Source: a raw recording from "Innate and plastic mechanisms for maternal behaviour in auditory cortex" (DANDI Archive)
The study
Virgin female mice can learn to retrieve isolated, calling pups while co-housed with a mother and litter. The authors imaged calcium in excitatory or inhibitory auditory cortex neurons of female mice while playing pure tones, recorded pup calls or tempo-morphed calls, to ask how much sensitivity to pup calls is innate and how experience and oxytocin shape it.

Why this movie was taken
It belongs to the pure-tone recordings from a pup-experienced (co-housed) virgin, mouse EV30 (C57BL/6), left auditory cortex in vivo. Tones were in half-octave steps; their times are not stored. Single grey panel: two-photon imaging of a calcium indicator (type not recorded) in excitatory neurons; a cell brightens as calcium rises with firing. Imaging rate about 3.9 frames/s; the clip is 58.62 s (230 frames) from raw frames 902-1135 of 1450. Each frame is a running mean of 5 frames (1.3 s), lightly smoothed, at fixed contrast, so fast events are blurred in time. Motion and bleaching are not corrected; remaining fine flicker is photon noise. Scale not recorded; orientation may be rotated or mirrored.

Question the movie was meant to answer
Do excitatory cells change brightness during tone playback, and if so which cells, when and for how long?

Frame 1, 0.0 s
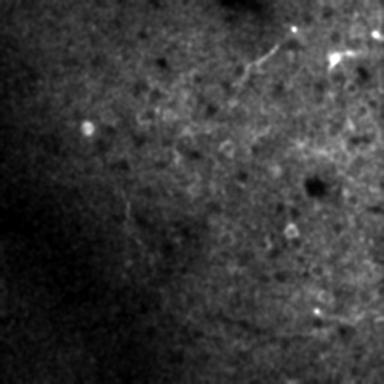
Excitatory neurons of the left auditory cortex, probably in the upper layers, sit here in a dense felt of dendrites and axons. Sound reaches them from the cochlea through brainstem, midbrain and auditory thalamus, and each neuron tends to fire for a limited range of frequencies. Spikes open voltage-gated calcium channels; calcium enters within milliseconds and is cleared over hundreds of milliseconds or longer, so the indicator reports bursts better than single spikes. The tones test which neurons respond in this pup-experienced female, and inhibition normally keeps such responses sparse and brief.

At the start most neurons look quiet: a few somata appear as faint rings, as expected when indicator fills the cytoplasm but not the nucleus, against a diffuse neuropil glow. Dark round gaps are probably unlabelled cells or capillaries cut across, and the largest a vessel. A few very bright structures stand out, including an angular soma with a process, a filled round cell, and a long, thin dendrite-like process. High calcium or heavy indicator expression could explain them; a filled nucleus often marks overexpression or poor health. One frame cannot separate these, so only brightening and decay will identify activity. The dim side probably has weaker expression or poorer optical access, so silence there would mean little.

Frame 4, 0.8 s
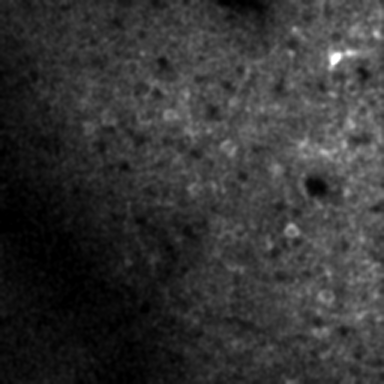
Several structures lose signal together within 0.8 s, which suggests either the end of a shared burst or tissue moving slightly out of the focal plane. The filled round neuron falls to a faint ring at the neuropil level, while the long dendrite-like process, its neighbouring bright spot and the spot with a fine process near the lower ring-shaped cells also nearly vanish. If this is activity, spiking has stopped and pumps and buffers are clearing calcium from somata and dendrites; the 1.3 s averaging could turn an abrupt drop into this fade. But thin processes are easily lost by a few micrometres of axial brain movement, and a few somata elsewhere look crisper as these fade, so movement remains a serious alternative.

The angular soma and its process stay bright, so sustained calcium or heavy expression fits better there. The round cell's fade weakens the earlier idea that its brightness was simply static overexpression, unless focus shifted. Without tone times, a sound response cannot be claimed.

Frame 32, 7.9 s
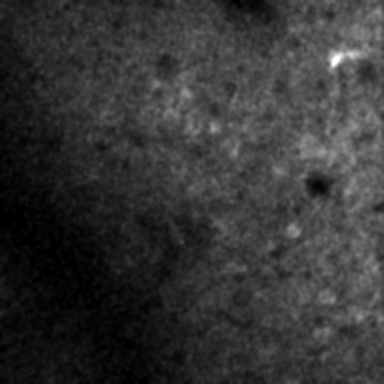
For about six seconds the excitatory neurons hold near baseline calcium: the same somata stay as faint rings, and none shows a clear rise and decay. Tones may well have played, but strong, prolonged firing is unlikely in these cells; a few spikes could be missed, given the averaging and the limited sensitivity of many indicators. Sparse firing held down by inhibition would look like this.

The tissue around the filled round neuron looks about as it did at 0 s, yet that neuron stays dark here. Its early brightness may therefore have been calcium that has since been cleared, although a small shift in depth at the start is not excluded.

By 7.9 s the tissue itself has probably moved. Ring-shaped somata soften, dark gaps between cells wash out, the large vessel's edge blurs, and the angular soma dims and loses its sharp outline. Vessels and unlabelled gaps carry no calcium signal, so spiking cannot explain their change; breathing, posture or muscle effort shifting the brain could. The small brighter spot among the upper-middle somata may therefore be a structure entering focus, not a firing cell.

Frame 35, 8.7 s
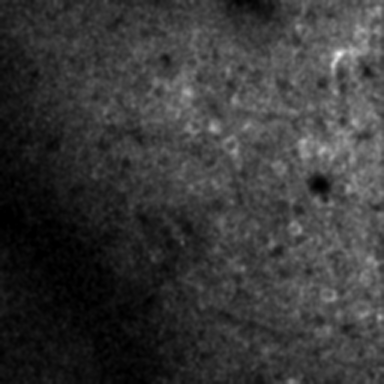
The cortex is still travelling to a different depth, and the neuropil, the felt of dendrites and axons between the somata, brightens as it goes. By 8.7 s the diffuse signal is about 9% above its level in the quiet stretch, after about 4% at 7.9 s. Synaptic activity and calcium entry spread across many neurites could raise it, perhaps with arousal as the animal moves; so could a slice with more labelled neurites. The rise begins with the movement, so it cannot be assigned to sound.

Over 0.8 s several neurons regain a cytoplasmic ring around a darker nucleus, most clearly below the small bright spot and among the lower somata. Calcium entry could brighten a ring, but it would not also sharpen the large dark gap, probably a vessel, and reveal a small gap beside it. Some of the earlier blur may be the running average mixing tissue positions.

The angular cell loses brightness along its sideways process while a thin, curved limb becomes clearer, which fits a different optical slice better than growth or retraction. The small bright spot persists as its neighbours sharpen; whether it is an active neuron or a bright structure now in focus remains open.

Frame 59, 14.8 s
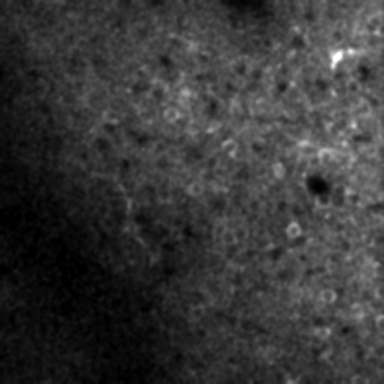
One excitatory neuron gives the first plausible calcium transient, while the cortex makes its longest and largest excursion so far. In the upper part of the field, toward the dim side, a filled soma with short processes emerges at about 9.7 s, peaks near 10.5 s, fades by 11.8 s and is gone by about 12.8 s. A short burst followed by calcium clearance would do this, with averaging broadening it. The tissue around it looks about as similar at 12.8 s as it did during the peak, and the angular cell keeps its outline, so the neuron fades without an obvious change of depth. That favours firing. The neuropil is also bright, about 11% above the quiet level near 9.5 s and again near 12.3 s; shared activity could do this, but the new depth may contribute, and no tone can be assigned.

The tissue then travels back. Between 13.8 and 14.8 s, the angular cell regains its bright body and sideways process, the probable vessel's dark profile widens, the small bright spot thins to a sliver, and a fine, probably dendritic process appears in the dim tissue. These joint changes fit a depth shift. The small spot is therefore probably a structure belonging to the slice visited from about 8 to 13 s, rather than a firing cell.

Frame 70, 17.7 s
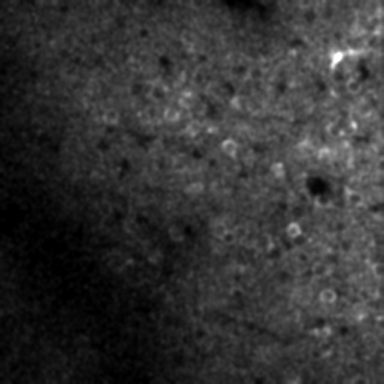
The cortex is probably still drifting slowly through the focal plane, and its excitatory neurons show no clear burst of firing. The fine process in the dim tissue, with a short one above it, is visible until 15.4 s and almost gone by 15.9 s. Calcium clearing from an active dendrite could take this long, but unlabelled gaps are also changing: new ones open among the upper and middle somata, and a dark oblique streak, perhaps a small vessel, becomes clearer in the lower tissue. A brief depth shift therefore explains the process more simply.

From 16.6 to 17.7 s, some somata become more complete cytoplasmic rings, including one between the angular cell and the vessel. That ring's late brightening could include a small calcium rise, but a ring beside the angular cell sharpens at the same time, favouring focus. The angular cell stays bright for about three seconds without decaying, so heavy expression or persistently high calcium fits better than a brief tone response.

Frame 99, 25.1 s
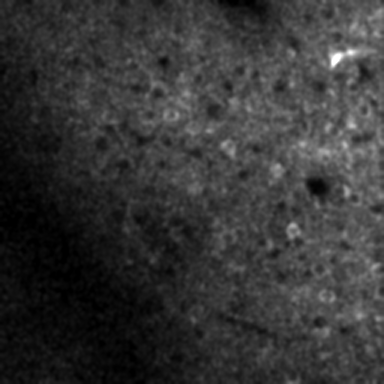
One excitatory neuron among the upper-middle somata probably fires a burst near 20.2 s. It appears as a filled soma with a short, probably dendritic process, rising from about 19.5 s, peaking at 20.2 s and gone by 21.5 s. Spiking that loads soma and dendrite with calcium, then pumps and buffers clearing it, would last about this long after averaging. Neighbouring rings soften briefly, the angular cell changes outline slightly, and a fine process shows in the dim tissue, so depth did shift a little. But the tissue around the neuron at 20.2 s looks as similar to 23 s, when the cell is invisible, as steady frames look to one another. A heavily labelled cell brought in by movement should not vanish from a matching slice, so firing is the better reading.

The neuropil brightens with it, to about 5% above the quiet level near 20 s, and again by about 3% near 25 s, when no neuron flashes. A common input reaching many neurites, such as a sound, could do this, as could arousal. By 25.1 s a dark gap lies about where the neuron was. The angular cell stays bright throughout, and the tone times needed to name a response are missing.

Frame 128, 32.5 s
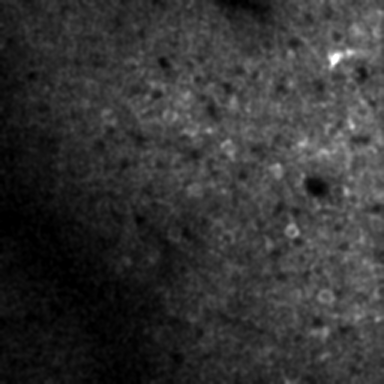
The excitatory neurons stay near baseline calcium for these seven seconds; none shows a rise and decay that stands out from flicker. The tissue is about as steady as in the first quiet stretch, apart from a small shift near 28 s, so this silence is fair evidence against strong firing. The large vessel keeps its outline, and the same somata persist around it and below it as weak rings or patches. Sparse firing, or tones outside these cells' preferred frequencies, would look like this, and isolated spikes could still be missed.

The neuropil is less flat than the somata: it reaches about 6% above the quiet level near 28 s and returns to it by 32.5 s. Weak activity shared by many neurites could do this without any soma standing out, but the shift at 28 s may also contribute. Other small changes fit slight drift: the fine process in the dim tissue is lost early, the unlabelled oblique streak, perhaps a small vessel, weakens, and a lower soma shows a more complete cytoplasmic ring by 32.5 s. The angular cell stays bright, which fits heavy expression or chronically high calcium. The neuron that flashed near 20.2 s does not return, although its surroundings look the same, as expected after a single burst.

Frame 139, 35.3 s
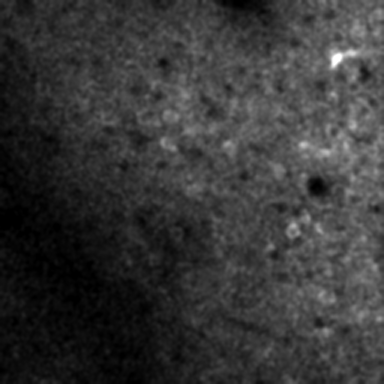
The upper-middle neuron that flashed near 20.2 s brightens again from about 34.8 s, probably firing a second time as other structures begin to light up. It now shows cytoplasm around a darker nucleus, so the optical slice may differ slightly, but the tissue around it looks much as it did in the quiet stretches, when the cell was invisible. Until about 34 s the excitatory neurons stay near baseline; a fine, probably dendritic process runs toward the angular cell around 33.5 s, then is lost. The neuropil then climbs, from about 4% above the quiet level at 34 s to 8% at 35.3 s, and two small spots emerge beside the ring-shaped cell below the vessel. Sound-driven input to several neurons could do this.

The cortex is also shifting in depth. The vessel's dark profile has become rounder, small unlabelled gaps have softened and the unlabelled oblique streak has sharpened since about 34.3 s, none of which firing explains. The lower ring loses its outline and the patch-like soma near the vessel fades, as expected if they leave focus. Movement and activity may therefore coincide, and decay of the new spots at stable depth is the test for them. The angular cell stays bright throughout.

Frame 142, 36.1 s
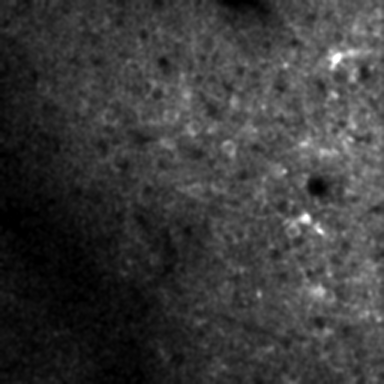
Several neurons or neurites brighten together, most simply because shared input is driving calcium into them while the cortex also shifts in depth. Two structures beside the ring-shaped neuron below the vessel climb through the interval: one compact like a small soma cap, the other elongated like a short piece of dendrite; they could belong to one cell or two. A hazy soma in the lower tissue rises with them from about 35.6 s, and the neuropil reaches about 12% above the quiet level. Their even climb need not be slow calcium entry, since the averaging would turn a sudden burst, or a sudden shift, into the same ramp.

Focus change is clearly under way: the adjacent ring thins and dims, other somata among the upper-middle neurons resolve into rings, new unlabelled gaps open, and the oblique streak fades. This movement could expose a few labelled structures, and may add to the neuropil rise through a change of slice. The upper-middle soma that brightened by 35.3 s peaks near 35.6 s and is weaker by 36.1 s, so any shared burst was brief in that cell. The pair gains far more signal than its neighbours, which suggests local firing on top of movement.

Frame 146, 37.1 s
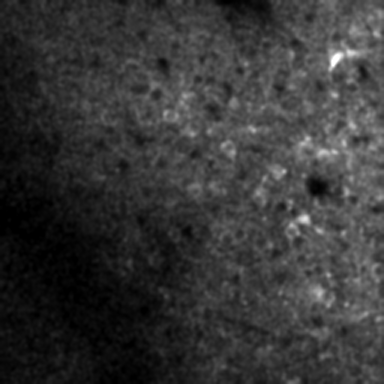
The paired structures below the vessel are losing their signal, together with the hazy soma in the lower tissue and the wider neuropil, so calcium may be clearing from many elements at once even as the cortex shifts. The elongated piece fades first and is nearly lost by 37.1 s, while the compact one shrinks more slowly; the hazy soma peaks near 36.6 s, then weakens. The neuropil falls from about 12% to 5% above the quiet level. Thin dendrites clear calcium faster than somata because of their high surface-to-volume ratio, which would give this order; a thin process also leaves focus sooner.

Movement is still present: the vessel's dark profile broadens, the angular cell becomes a wedge, and the patch-like soma near the vessel and rings among the upper-middle neurons grow clearer while the pair dims. Decay at a stable depth is therefore not yet shown for the pair, and neither cause can be ruled out. With 1.3 s averaging, the underlying event may have lasted a second or less. The bright neuron seen among the upper-middle somata earlier does not return here.

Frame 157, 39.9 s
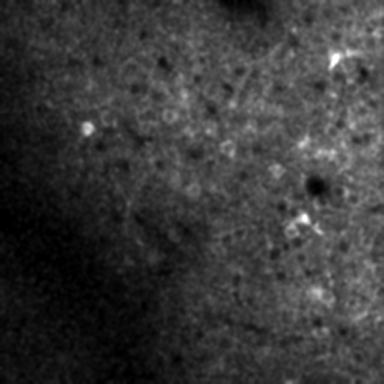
The pair of structures below the vessel probably fires again, and a second neuron lights up on the dim side. The pair nearly vanishes by 38.1 s, then returns from about 38.6 s, with the elongated piece peaking near 39.4 s and the compact one near 39.7 s. The tissue immediately around it looks as similar between trough and peak as steady frames do, so a change of depth is a poor explanation; renewed calcium entry is better. The hazy soma beside the lower ring fades and returns with the pair, and the neuropil rises with them from about 2% to 10% above the quiet level, as shared input to a local group would produce. The ring touching the pair persists at the trough.

A filled, round soma in the upper-middle tissue toward the dim side is absent at 39.4 s, faint at 39.7 s and bright by 39.9 s. A burst that rapidly loads the soma with calcium is plausible. Fine, probably dendritic processes become clearer above and below it, and the tissue there is changing, so a depth shift could also have helped expose it; its decay among stable neighbours will be the test. The angular cell stays bright, and no tone can be assigned.

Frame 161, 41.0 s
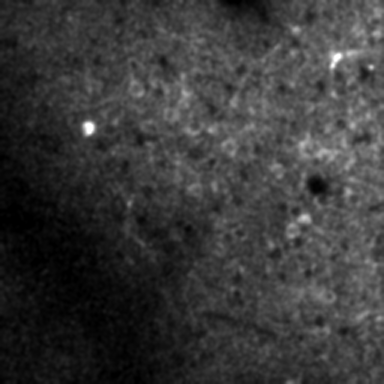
The filled round neuron on the dim side goes on brightening as the neuropil also peaks, so it is probably firing strongly while the cortex shifts in depth around it. Its signal climbs until about 40.4 s, then stays near the display limit through 41.0 s, which could hide a further rise or early decay. The diffuse neuropil reaches about 11% above the quiet level near 40.4 s, so activity rises across many neurites as well, unless the new slice simply contains more label. A filled nucleus also fits overexpression, and the decay needed to decide has not come.

The neighbours are less stable than before: one upper-middle ring softens as another soma gains a ring by 41.0 s, the unlabelled oblique streak sharpens, a branched, probably dendritic process shows in the dim tissue, and a spot appears beside a gap near the angular cell. The pair below the vessel fades again, the elongated piece most completely, while the touching ring persists; the hazy soma lower down also dims. Faster calcium clearance from a thin dendrite than from a soma would give this order, although the moving tissue could contribute. Sound-driven input could link the round neuron and the neuropil, but no tone time is available to test it.

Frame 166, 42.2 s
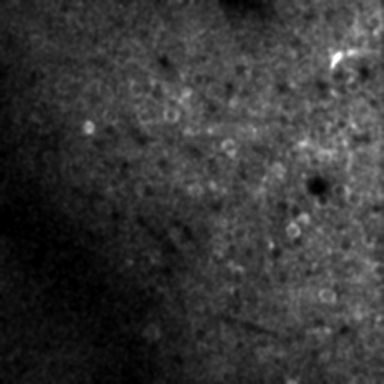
The filled round neuron on the dim side loses much of its signal, but the cortex is changing depth at the same time, so this is not clean evidence that a burst has ended. The soma stays near the display limit until 41.2 s, drops sharply by 41.5 s, then holds a moderate level to 42.2 s. Pumps and buffers clearing calcium would more likely give a continuing decline; a step then a plateau better fits one or two very bright raw frames leaving the running average, from either a brief movement or a brief calcium peak.

Other structures favour movement. The process in the dim tissue and the spot beside the gap near the angular cell disappear, while several neurons regain crisp cytoplasmic rings, including the one touching the pair below the vessel and another lower down. The pair's compact member dims further. The round neuron's persistence suggests moderate resting calcium or strong labelling in this slice. The angular cell remains bright, and no shared rise appears.

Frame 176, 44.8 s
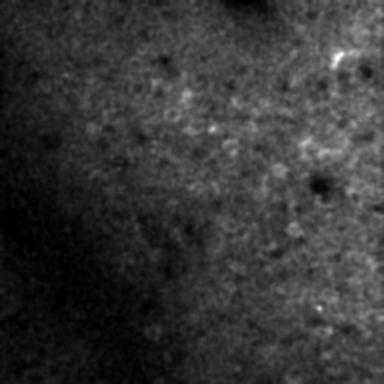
The filled round neuron on the dim side loses the rest of its bright signal, and this time the tissue around it holds still, so calcium clearance is the better explanation. It weakens by 43.0 s and is almost gone by 43.5 s, while its surroundings look as alike between 42.0 and 43.5 s as steady tissue does. The compact member of the pair below the vessel also disappears, between about 43.0 and 44 s, among similarly unchanged neighbours. Two cells ending bursts would do this. The vessel's dark profile widens slightly, so some movement remains, and the averaging makes both declines look slower than they may be.

Far out in the dim tissue, another soma emerges as a ring around a dark nucleus from about 42.2 s, is clearest near 43.3 s and fades by 44.8 s. Its excluded nucleus suggests a healthy labelled neuron; a modest calcium rise or a passing change of slice could explain it. Several other excitatory neurons hold steady rings from 43.5 to 44.3 s without a clear transient.

By 44.8 s many rings soften, the lower ones almost vanish, and two small spots brighten, one in the lower tissue and one upper-middle. Here a depth shift fits best, although local calcium in a process remains possible. The angular cell stays bright.

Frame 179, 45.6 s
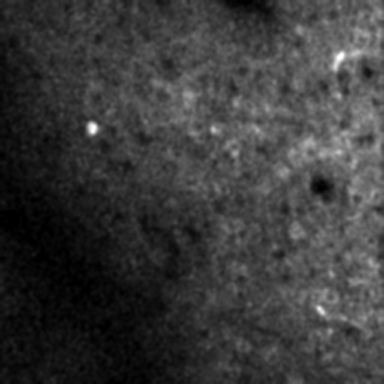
The filled round neuron on the dim side brightens again about five seconds after its previous peak, with a strong rise in the surrounding neuropil, so renewed firing is likely even though the cortex is also changing depth. It is only a faint patch at 44.8 s, then climbs steadily to near the display limit by 45.6 s. The diffuse neuropil climbs at the same time, from about 6% to 15% above the quiet level, the strongest rise so far. Widespread synaptic activity and calcium entry could do this; a different slice or an aroused, moving animal could contribute.

Over the same 0.8 s, the small spot in the lower tissue lengthens into a bright segment with a fine, probably dendritic or axonal process, which is far too quick for growth. Rings among the upper-middle neurons dissolve, and the vessel's dark profile becomes rounder, so movement is certain. A filled round cell and a spot with a fine process were also bright together at 0 s, but the rest of the tissue now looks unlike that frame, so a simple return to the same depth is a poor explanation. The round neuron has been bright in unlike slices and dark in one resembling 0 s, which points to activity as well as labelling. The angular cell stays bright.

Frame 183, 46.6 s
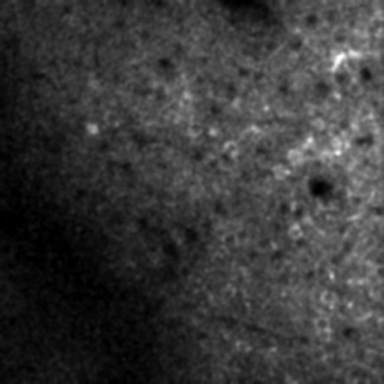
The filled round neuron on the dim side is losing its signal again while other somata gain signal above the vessel, and the cortex is still shifting, so calcium clearance and loss of focus cannot be separated for this fade. The cell stays near the display limit until about 46.1 s, weakens by 46.3 s and is only moderately bright by 46.6 s. The bright segment in the lower tissue goes earlier, with its fine process nearly lost by 46.1 s. A thin neurite clears calcium sooner than a soma and also leaves focus sooner; saturation could hide the start of the round cell's decline.

The neuropil peaks near 45.8 s, about 16% above the quiet level, and is falling by 46.6 s, in step with the round neuron. Meanwhile neurons above the vessel and in the lower tissue regain crisp rings, unlabelled gaps reopen, and a fine, probably dendritic process reappears near the angular cell. Two somata above the vessel brighten clearly, one near 46.1 s and one near 46.3 s, so a calcium rise spreading through local neurons is possible, but their edges and nearby gaps sharpen together. The coincidence of cells and neuropil suggests shared activity on top of movement; a tone could have started it, but none can be timed.

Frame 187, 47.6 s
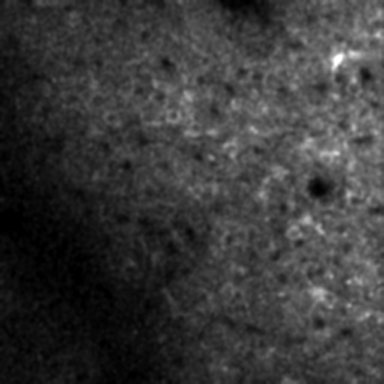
The cortex is probably returning to a depth it passed through around 36 to 39 s, and a familiar set of neurons and processes brightens again, perhaps with renewed firing. The pair below the vessel re-emerges by 46.8 s, is well formed by 47.1 s and then holds, while the hazy soma in the lower tissue brightens with it. These structures also rose and fell together before. A shared depth can link them, and the lower ring-shaped cells do give way to that soma and an unlabelled gap; but the pair has also been dark in similar slices, so depth alone is not enough to make it bright. Shared input would explain the rest. The neuropil stays high, about 12% above the quiet level.

The filled round neuron is nearly gone by 47.1 s as the pair appears. The two were bright together near 40 s, so a separate depth need not explain this; they may simply fire at different times. Two upper-middle neurons gain cytoplasmic rings with dark nuclei from 46.8 s, and fine, probably dendritic processes resolve in the dim tissue by 47.4 s. The brighter ring might include some calcium entry, but its sharpening favours focus. The angular cell stays bright.

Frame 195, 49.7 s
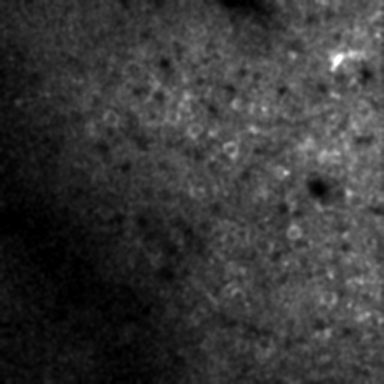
The pair below the vessel and the hazy soma in the lower tissue lose their signal while the tissue near them changes little, so calcium clearance after a burst explains their fade well. Both members of the pair are bright until 47.9 s. By 48.4 s the elongated piece is gone, the compact one is faint, and the hazy soma has dispersed. Most of this loss falls within half a second, shorter than the averaging window, which suggests a few bright raw frames leaving the average: a brief firing episode, or a brief movement. The cells and gaps around both structures look nearly as alike at 47.9 and 49.4 s as steady tissue does, which favours firing. The neuropil falls too, from about 12% to 9% above the quiet level.

The cortex has not returned to the slice of the quiet stretches, since the field at 49.7 s still resembles that around 37 to 47 s more closely. Small shifts continue: the neuron touching the pair becomes a crisp ring by 48.6 s, others sharpen among the upper-middle neurons, and the vessel's profile turns oblique. A small bright spot appears beside the patch-like soma near the vessel around 48.6 s and persists as that soma fades. Local calcium in a process is possible, but a labelled structure entering focus is likelier. The angular cell stays bright.

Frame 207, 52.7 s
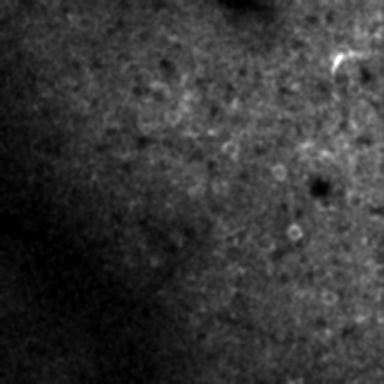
The cortex is probably drifting slowly through the focal plane, bringing two excitatory neurons near the vessel closer to mid-soma, with no clear transient. The neuron below the vessel blurs into a filled wedge by 50.7-51.2 s, then becomes a crisper, brighter ring around a dark nucleus by 52.2 s. The patch-like soma beside the vessel also opens into a ring. Calcium entry could brighten both rings of cytoplasm, and a small rise cannot be excluded, but other changes point to depth: rings toward the dim side and in the lower tissue are lost by about 51.2 s, another upper-middle ring emerges, and an unlabelled oblique streak opens in the dim tissue.

The diffuse neuropil keeps declining, from about 9% to 4% above the quiet level, as shared activity subsides or the tissue nears its earlier slice. The angular cell shows more of its thin, curved limb while staying bright. The small spot beside the patch-like soma is gone by 50.7 s, so it was brief. From 52.2 to 52.7 s both rings hold, offering a steadier baseline.

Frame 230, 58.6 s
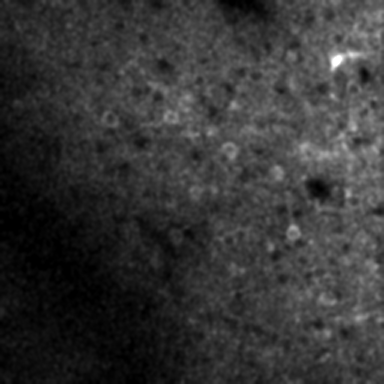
The excitatory neurons stay near baseline calcium for these last six seconds, with no rise and decay that stands out from flicker. The same rings persist below the vessel and among the upper-middle neurons, so this is a fairly good test for strong firing, though isolated spikes could be missed. The neuropil stays low as well, within about 4% of the quiet level. Tones outside these cells' preferred frequencies, or responses kept sparse by inhibition, would look like this.

Slight drift continues. The soma beside the vessel loses its dark nucleus by 53.8 s and stays a filled patch; a slice nearer the cell's edge explains this better than calcium entry. Another ring emerges toward the dim side and mostly persists. The angular cell shifts between curved limb and compact wedge but never decays, favouring heavy labelling or chronically high calcium.

The filled round neuron and the pair below the vessel stay hidden. Steady tissue alone does not tell which cause linked them to the earlier movement: cells at another depth and silent cells both look like this. Without tone times no single event can be named a tone response, but the flashes near 10.5, 20.2, 35.6, 40.7 and 45.8 s are spaced near multiples of five seconds, which a regularly repeated sound could produce.

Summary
Excitatory neurons in auditory cortex receive sound-driven input through the thalamus. Firing admits calcium, which brightens the indicator until pumps and buffers clear it, while inhibition normally keeps responses sparse and brief. Here most neurons stayed near baseline, as faint cytoplasmic rings around dark nuclei. A few lit up for one to three seconds: a soma at 9.7-12.3 s, an upper-middle neuron at 19.5-21.2 s and again at 34.8-36.4 s, a filled round cell at 0, 40-43 and 45-47 s, and a pair of structures below the vessel three or four times between 35 and 48 s. The neuropil brightened with many of them, by 5 to 16% over its quiet level.

The cortex also moved through the focal plane, most at 8-14 s and repeatedly from 35 to 50 s; unlabelled gaps and the vessel profile changed then. The steadiest stretches were about 2-7, 16-19 and 22-27 s. Movement explains much of the change in rings and outlines, but not every flash: several cells faded, or were dark, while the tissue around them looked the same.

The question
Some excitatory cells probably did change brightness from firing. The best evidence is the upper-middle neuron near 20.2 s, whose surroundings match 23-26 s, when it is dark; the pair, which rose from 38.1 to 39.7 s among unchanged neighbours; and the round cell's fade from 42.0 to 43.5 s. The soma near 10.5 s is a good candidate. Most other neurons showed no strong, sustained firing, though isolated spikes could be missed.

Tone times are not stored, so no event can be matched to a tone or frequency. However, the neuropil rises tend to recur about every 5.1 s (near 9.5, 20, 25, 36, 40.4 and 45.8 s, with a few rises off this beat). A second mouse played half-octave tones shows the same period at the same phase from the start of its recording, whereas pup-call playback to this mouse does not. A tone-driven response is therefore likely for the population, with moderate confidence. Tone-triggered movement could add to it.

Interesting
1. The angular cell is bright for nearly the whole clip, dimming to less than half only while the tissue was displaced at about 8.5-13.5 s. Overexpression, chronically high calcium or even an autofluorescent non-neuronal cell could explain this; I am confident only of its persistence. Spectral imaging, a calcium-independent marker and later histology would separate them.

2. The round cell and a lower segment with a fine process are bright at both 0 and 45.6 s, yet the rest of the tissue looks unlike between those times, while the slice near 3 s resembles 0 s without them. Co-activity is therefore more likely than a shared depth, with moderate confidence. A z-stack and simultaneous imaging of a structural marker would test this.

3. Brain movement and bright cells often coincide. In other work, pure tones can trigger brief whisker movements with whole-body twitches and pupil dilation in mice [PMC13326863], so sound could cause both the activity and the movement; that is a guess here, since the movement itself showed no reliable 5.1 s rhythm. Synchronised body video, pupil size and tone times would tell.

